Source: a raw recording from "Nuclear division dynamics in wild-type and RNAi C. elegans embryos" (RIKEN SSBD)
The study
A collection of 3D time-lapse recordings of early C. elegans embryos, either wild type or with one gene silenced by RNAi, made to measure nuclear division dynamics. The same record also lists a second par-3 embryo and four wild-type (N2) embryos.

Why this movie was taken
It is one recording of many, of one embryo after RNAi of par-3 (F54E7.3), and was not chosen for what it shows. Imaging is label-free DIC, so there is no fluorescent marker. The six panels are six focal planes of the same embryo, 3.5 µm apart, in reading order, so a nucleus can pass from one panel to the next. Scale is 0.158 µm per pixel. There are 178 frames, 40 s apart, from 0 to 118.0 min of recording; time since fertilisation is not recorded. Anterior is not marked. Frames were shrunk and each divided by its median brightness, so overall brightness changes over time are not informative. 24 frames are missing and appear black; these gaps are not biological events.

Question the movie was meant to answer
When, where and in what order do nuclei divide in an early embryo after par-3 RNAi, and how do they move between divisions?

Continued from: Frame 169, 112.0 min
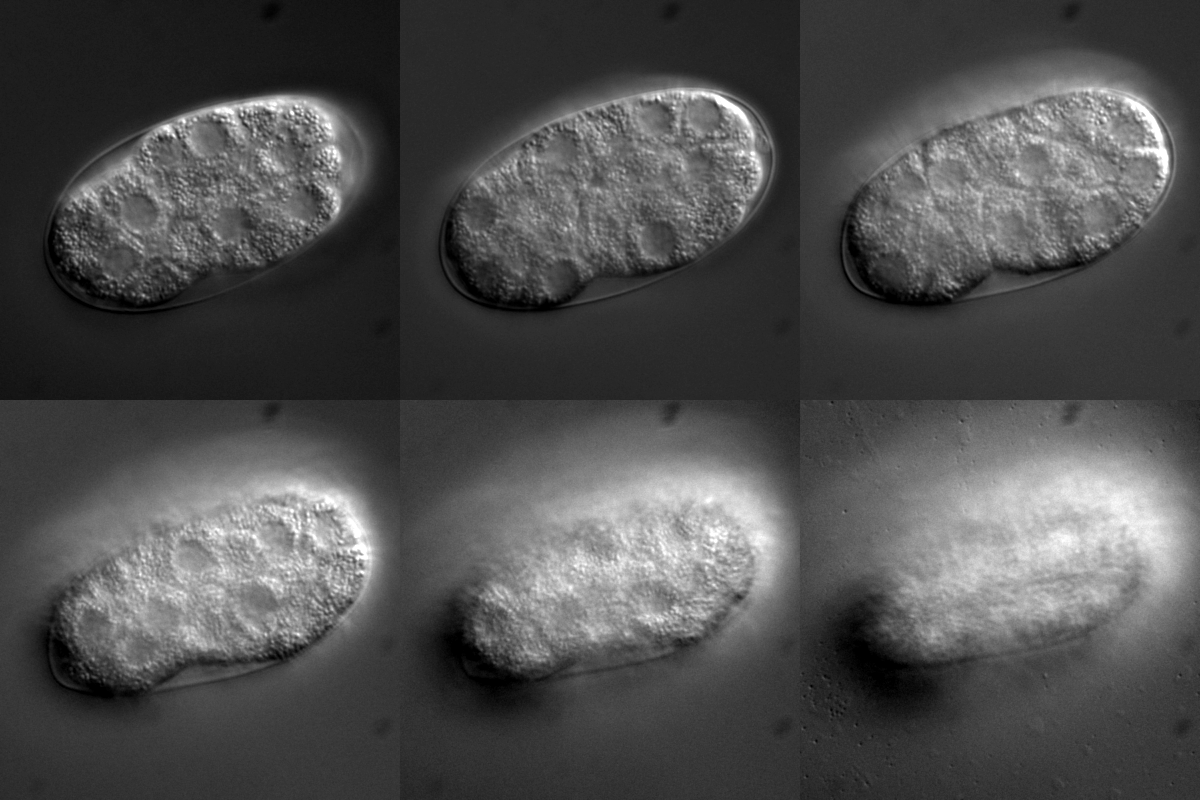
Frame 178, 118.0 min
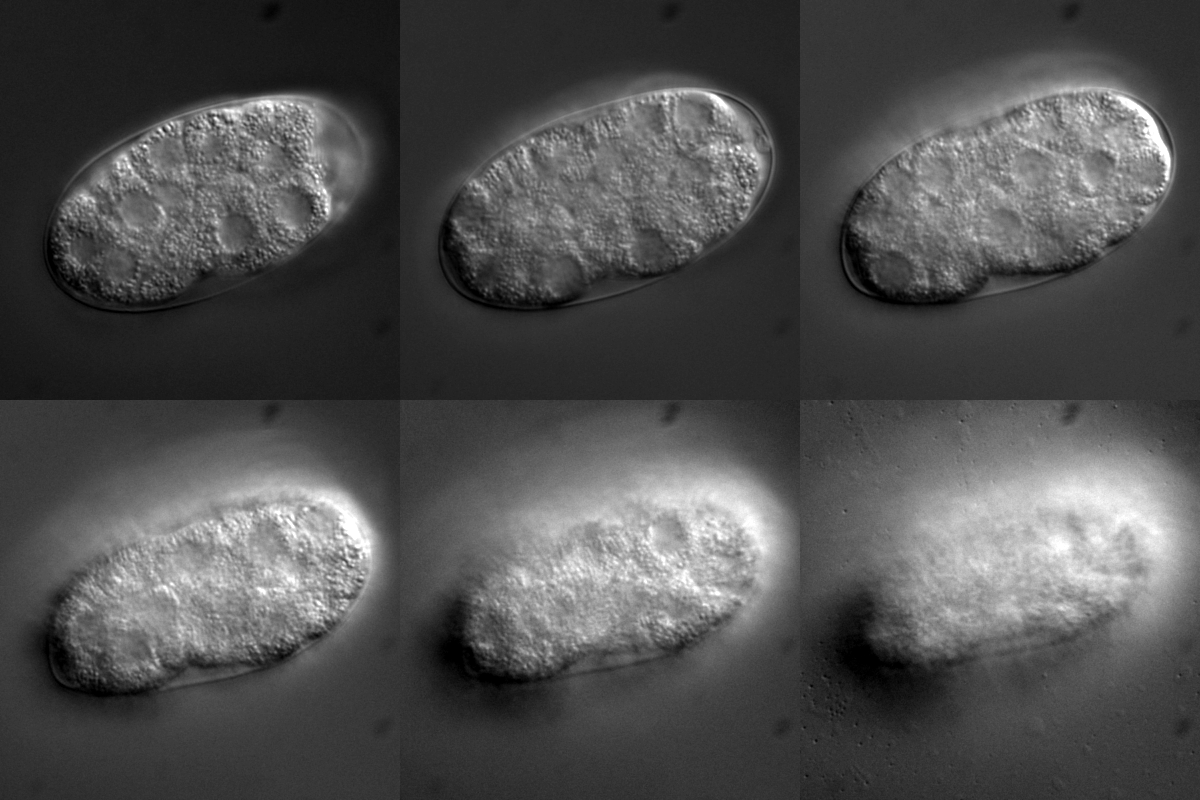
The embryo is leaving this interphase unevenly, with some nuclei probably entering mitosis while others stay intact. Two large upper nuclei, one mid-embryo and one near the pole farther from the flank concavity, stay sharply outlined without measurable growth, so they are still in interphase or early prophase. At least three others, one superficial and two deeper in the middle and presumed anterior parts, lose their outlines between about 114 and 117.3 min, while most of their neighbours in the middle planes keep theirs. Envelope breakdown would explain this, but no spindle or new furrow is resolved, and some nuclei may simply have changed depth.

Cells also shift in depth. At that same far pole, the upper cells withdraw from the eggshell while a sharp nucleus and granular cytoplasm emerge in deeper planes. A nucleus comes into view in the upper plane near the opposite pole. The embryo is probably tilting within its shell, or its cells are rearranging. The flank concavity persists without visible ingression.

The recording ends with an unevenly cycling embryo: the early divisions resemble par-3 loss, but later timing differences show that not all asymmetry was abolished.

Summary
The one-cell embryo first brings its pronuclei together (8.0 min), then centres them as the pair pivots (by 10.7–11.3 min), probably through dynein pulling on microtubules. Its envelopes break down by 12.7 min, and it cleaves nearly in half at 16.7 min. PAR-3 normally helps make this division unequal by polarising cortical pulling.

Both daughters lose their nuclear envelopes between 28.0 and 29.3 min, the anterior about 40 s ahead. They divide lengthwise within 2 min of each other, leaving a skewed row of four cells (39.3 min). These enter mitosis between about 45 and 48 min, the posterior end cell about a minute late, and eight nuclei are traceable at 56.0 min.

At the eight-cell stage, envelopes break down in a sweep from anterior (64.7–65.3 min) to posterior (after 66.7 min). In the next round an upper mid-embryo cell goes first (by 88.0 min), the upper anterior cell follows by 89.3 min, and the posterior-pole cell breaks down only after 92.0 min; roughly twenty nuclei are traceable by 112.0 min. Between mitoses, nuclei re-form, swell and shift as rounded cells flatten together. By 118.0 min some nuclei are probably entering mitosis.

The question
The movie answers this partly. Early order and place are clear: an equatorial first cleavage (16.7 min), two lengthwise, nearly synchronous divisions (31.3–34.7 min), and a third round within one short window (45.3–52 min). Later, posterior cells lag by about 2–3 min (64.7–69.3 min) and then about 5 min (87.3–94.0 min). Between divisions, the pronuclei centre, an anterior nucleus moves about 5 µm to its outer pole and then back inward, and one sister pair separates from 11 to 17 µm.

Missing frames and blurred deep planes prevent exact times and a complete lineage beyond eight cells. The equal cleavage and lengthwise second spindles fit par-3 loss best; the two-cell timing is weaker evidence, because two wild-type embryos of the same study lag by only about 1–2 min. Knockdown was not measured and anterior is inferred.

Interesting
1. The posterior lag seems to grow each round: about 40 s, 1 min, 2–3 min, then 5 min. Small inherited cycle differences could accumulate, from residual PAR polarity, PAR-3-independent cues or cell-size differences; cell size contributes to AB–P1 timing (PMC7972452). I am fairly sure of the later lags, less of the first two (one or two frames), and unsure of the cause. Lineage tracing with a histone marker, cell volumes and PAR-3 staining, compared with par-3 mutants, would help.

2. Third-round spindles differ: posterior ones follow the embryo's axis, while anterior ones look transverse or oblique (48.0–51.3 min). Cell shape and contacts, or remaining polarity, might orient them. I am moderately sure of the difference. Labelled centrosomes and membranes, with altered eggshell compression or removed contacts, could separate these causes.

3. A flank concavity persists while upper cells withdraw from the presumed anterior pole (112.0–118.0 min). This could be abnormal packing, embryo tilt or early inward movement; PAR-3 also has later roles in cell-contact polarity. I am confident of the concavity, not of its cause. Longer membrane-marker imaging with labelled endoderm precursors and myosin could test for ingression.

